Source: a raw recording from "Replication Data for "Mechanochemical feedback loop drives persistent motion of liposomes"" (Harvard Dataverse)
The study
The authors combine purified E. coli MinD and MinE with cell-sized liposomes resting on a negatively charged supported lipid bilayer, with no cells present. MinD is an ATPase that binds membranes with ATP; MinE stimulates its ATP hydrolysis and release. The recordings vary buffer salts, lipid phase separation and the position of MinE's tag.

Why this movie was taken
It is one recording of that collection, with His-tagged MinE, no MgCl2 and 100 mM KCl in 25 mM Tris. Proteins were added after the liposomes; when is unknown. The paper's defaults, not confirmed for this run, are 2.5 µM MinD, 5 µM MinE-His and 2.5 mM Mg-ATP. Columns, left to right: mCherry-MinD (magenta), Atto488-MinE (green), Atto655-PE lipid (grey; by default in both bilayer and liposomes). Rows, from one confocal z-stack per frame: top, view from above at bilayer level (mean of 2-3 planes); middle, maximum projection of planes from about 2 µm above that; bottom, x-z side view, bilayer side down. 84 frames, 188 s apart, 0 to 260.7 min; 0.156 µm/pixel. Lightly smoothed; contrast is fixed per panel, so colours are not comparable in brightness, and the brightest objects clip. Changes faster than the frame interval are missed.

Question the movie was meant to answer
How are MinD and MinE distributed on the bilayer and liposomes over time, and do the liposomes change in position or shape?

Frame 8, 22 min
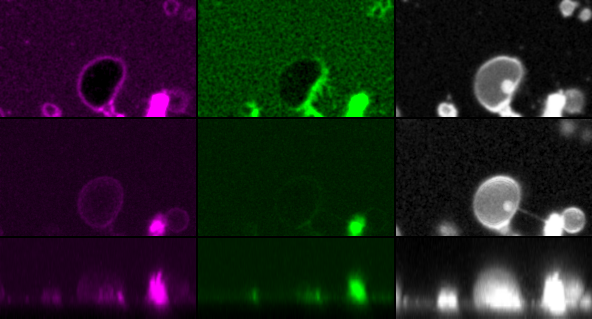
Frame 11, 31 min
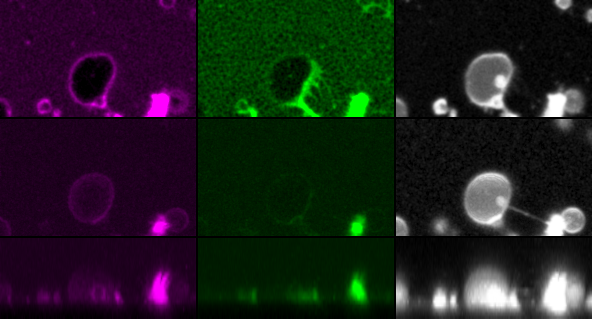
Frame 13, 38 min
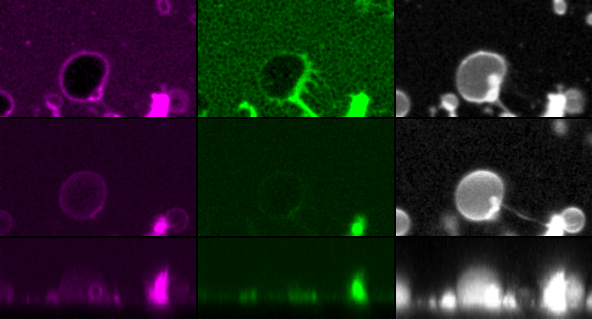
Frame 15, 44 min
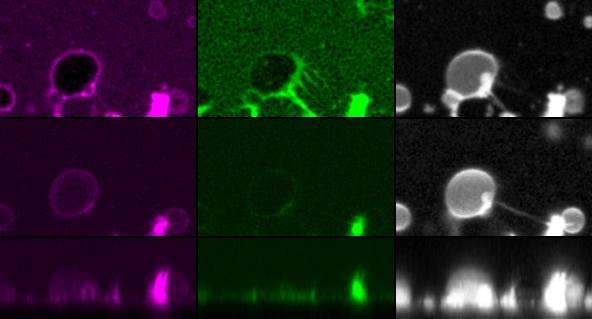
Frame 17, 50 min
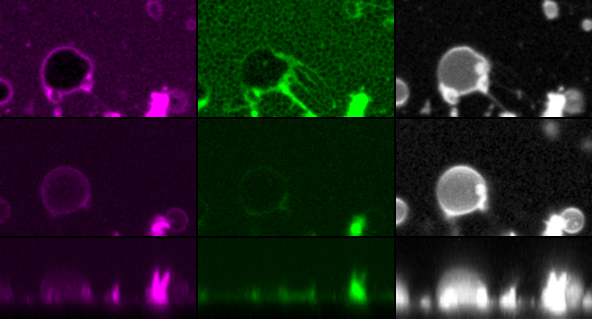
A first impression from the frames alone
MinE leaves a long-lived, aligned imprint of the liposome's path that merges with the stationary mesh. Seen: near-parallel MinE lines lengthen behind the receding rear and stay on the ground it left. They are still recognisable at 261 min, long after the liposome has largely left view, while the mesh elsewhere is roughly isotropic. Several lines near the rear carry faint lipid, but most farther out show no lipid and little MinD. Inference: thin membrane fibres, or the moving rear itself, may template the orientation of a Min pattern that then sustains itself, giving the bilayer a spatial memory. Directional growth behind a moving boundary is known in other pattern-forming systems, but the background does not mention it here.

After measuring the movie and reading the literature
Moving liposome leaves aligned MinE lines behind it
In one recording of one liposome, the MinE protein mesh that re-formed on part of the ground it left was drawn out into lines roughly at right angles to its receding edge, and most of that alignment lasted 2-3 hours, partly where no membrane thread could be detected.

Limits first. This is one liposome in one movie, with lasting alignment in one of two track segments. The test that would separate the moving edge from its membrane fibres, a passage without fibres, is not available here. One of four other movies shows something similar, by eye only.

What is seen: as the liposome slides left, the ground it uncovers late in its passage does not fill with the round-celled MinE mesh seen elsewhere. It fills with long, near-parallel lines, still there at the end. Line coherence is 0.56-0.61 at f37-46 nearest the liposome and 0.38 at 261 min, against a mean of 0.12 and a maximum of 0.27 in undisturbed mesh. Alignment ends at the edge of the footprint, which averaging of planes, smoothing or drift would not produce.

The first reader's wording needs three changes. The lines follow the receding rear's local normal (about 0.9) rather than the path (0.3-0.55), although a single axis already gives 0.66-0.81. They are aligned from the first scorable frames, although outer lines sharpened later. And they last no better than ordinary mesh: f46 to f83 correlates at 0.75-0.86 in the track and 0.83-0.86 outside. The track inherits the mesh's near-stillness. On the early track, before the mesh matured, alignment mostly went within about 30 min.

Do membrane fibres hold the lines? Partly. Averaged lipid images show a lasting branched fibre network under the lines on the left. Along the one line traced, the left part keeps lipid; the middle lost it by about f46, and MinE there fell to half or less but stayed; the outer part showed no lipid over f31-84 and is still present at f80. MinD is depleted on lipid-free ground, as along mesh lines, but not on fibre-bearing ground. So on this line a visible fibre is not needed to keep MinE. Whether one is needed to start it is untested: glare hides newly exposed ground and other fibres are near.

The best reading, inferred, is that the MinE-rich rear and its fibres orient the mesh as it re-forms, and a nearly stationary pattern keeps that. Fibres alone, or threads below detection, remain possible.

Elsewhere: a similar comb appears in the same buffer. Fig-1 shows no excess coherence, though all its fibre pixels lie on MinE lines and most of those lines carry no detected lipid. In Extended-Data-Fig-4 spokes do not last.

The source paper could not be read, so it may describe this. Near-static, history-dependent Min patterns are in print, as is ordering by fixed geometry; an imprint left by a moving liposome was not found in the searches made.

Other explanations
(1) Fibres alone set the orientation and the edge plays no part. Fibres once reached x about 61 and could orient their neighbours; the strongest, most aligned lines carry fibres. About 18%.
(2) Every lasting line is held by a thread below detection. Against: no mean lipid signal on x62-85 (null sd 0.8-1.6, against +4 to +7 on fibre) and MinD depleted there. For: thinner threads are not excluded, glare hides the first frames after exposure, and the test is one line. About 15%.
(3) The passage altered the bilayer itself (lipid transfer, defects, residue). Not testable here. About 5%.
(4) Chance anisotropy, drift, lighting or projection. Against: footprint-bounded coherence and null windows; but it is one track. About 2%.

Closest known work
Nearest opened: PMC6922632 (passages read): native MinDE forms travelling and quasi-stationary patterns; a minimal construct's quasi-stationary outcome depended heavily on starting conditions. Same: near-static, history-dependent Min patterns. Differs, and left as new: a local orientation set behind a moving liposome.
PMC7986748 (passages read): MinDE with flat vesicles on a supported bilayer gives membrane tubule networks and spreading. Same: Min-driven membrane tubes. Differs: the passages describe no stationary mesh oriented by a moving vesicle.
PMC6117030 (passages read): membrane borders and grooves orient Min waves in simulation. Same: geometry sets orientation. Differs: fixed borders, travelling waves.
PMC7438520 (passages read): block-copolymer lines nucleate at and run parallel to a fixed boundary. Same: boundary-directed order. Differs: another system, parallel rather than perpendicular.
PMC9883515 and PMC4923923 (search extracts only): flow-directed and multistable Min patterns.

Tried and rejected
Alignment to the centroid path: 0.32-0.55, near the null of 0.26-0.49. Lines more stable than ordinary mesh: not so. Spread beyond the footprint: only 0.14-0.18. Fig-1 coherence: no difference; mesh-lipid correlation there is 0.58 on vacated ground but also 0.27 outside.
Lipid test is imperfect: undisturbed control 1 has r(MinE, lipid) +0.14 to +0.20 (null sd 0.08), control 2 -0.13 to -0.20, and the late upper window -0.14 to -0.35. Five-frame lipid contrast is too noisy to exclude a fibre locally (null sd 2.3 against 6-8), so longer averages were used.
Extended-Data-Fig-4 is mixed: the zone by the liposome keeps its pattern worse than far mesh over f65-110 (0.31 against 0.69-0.76) but better over f105-125 (0.59 against 0.06-0.41); liposome motion confounds this zone.
Not run: several traced lines, a fibre-free passage, measured alignment in Combined-Stacks (tilted view). The call budget is spent; a last search was refused.

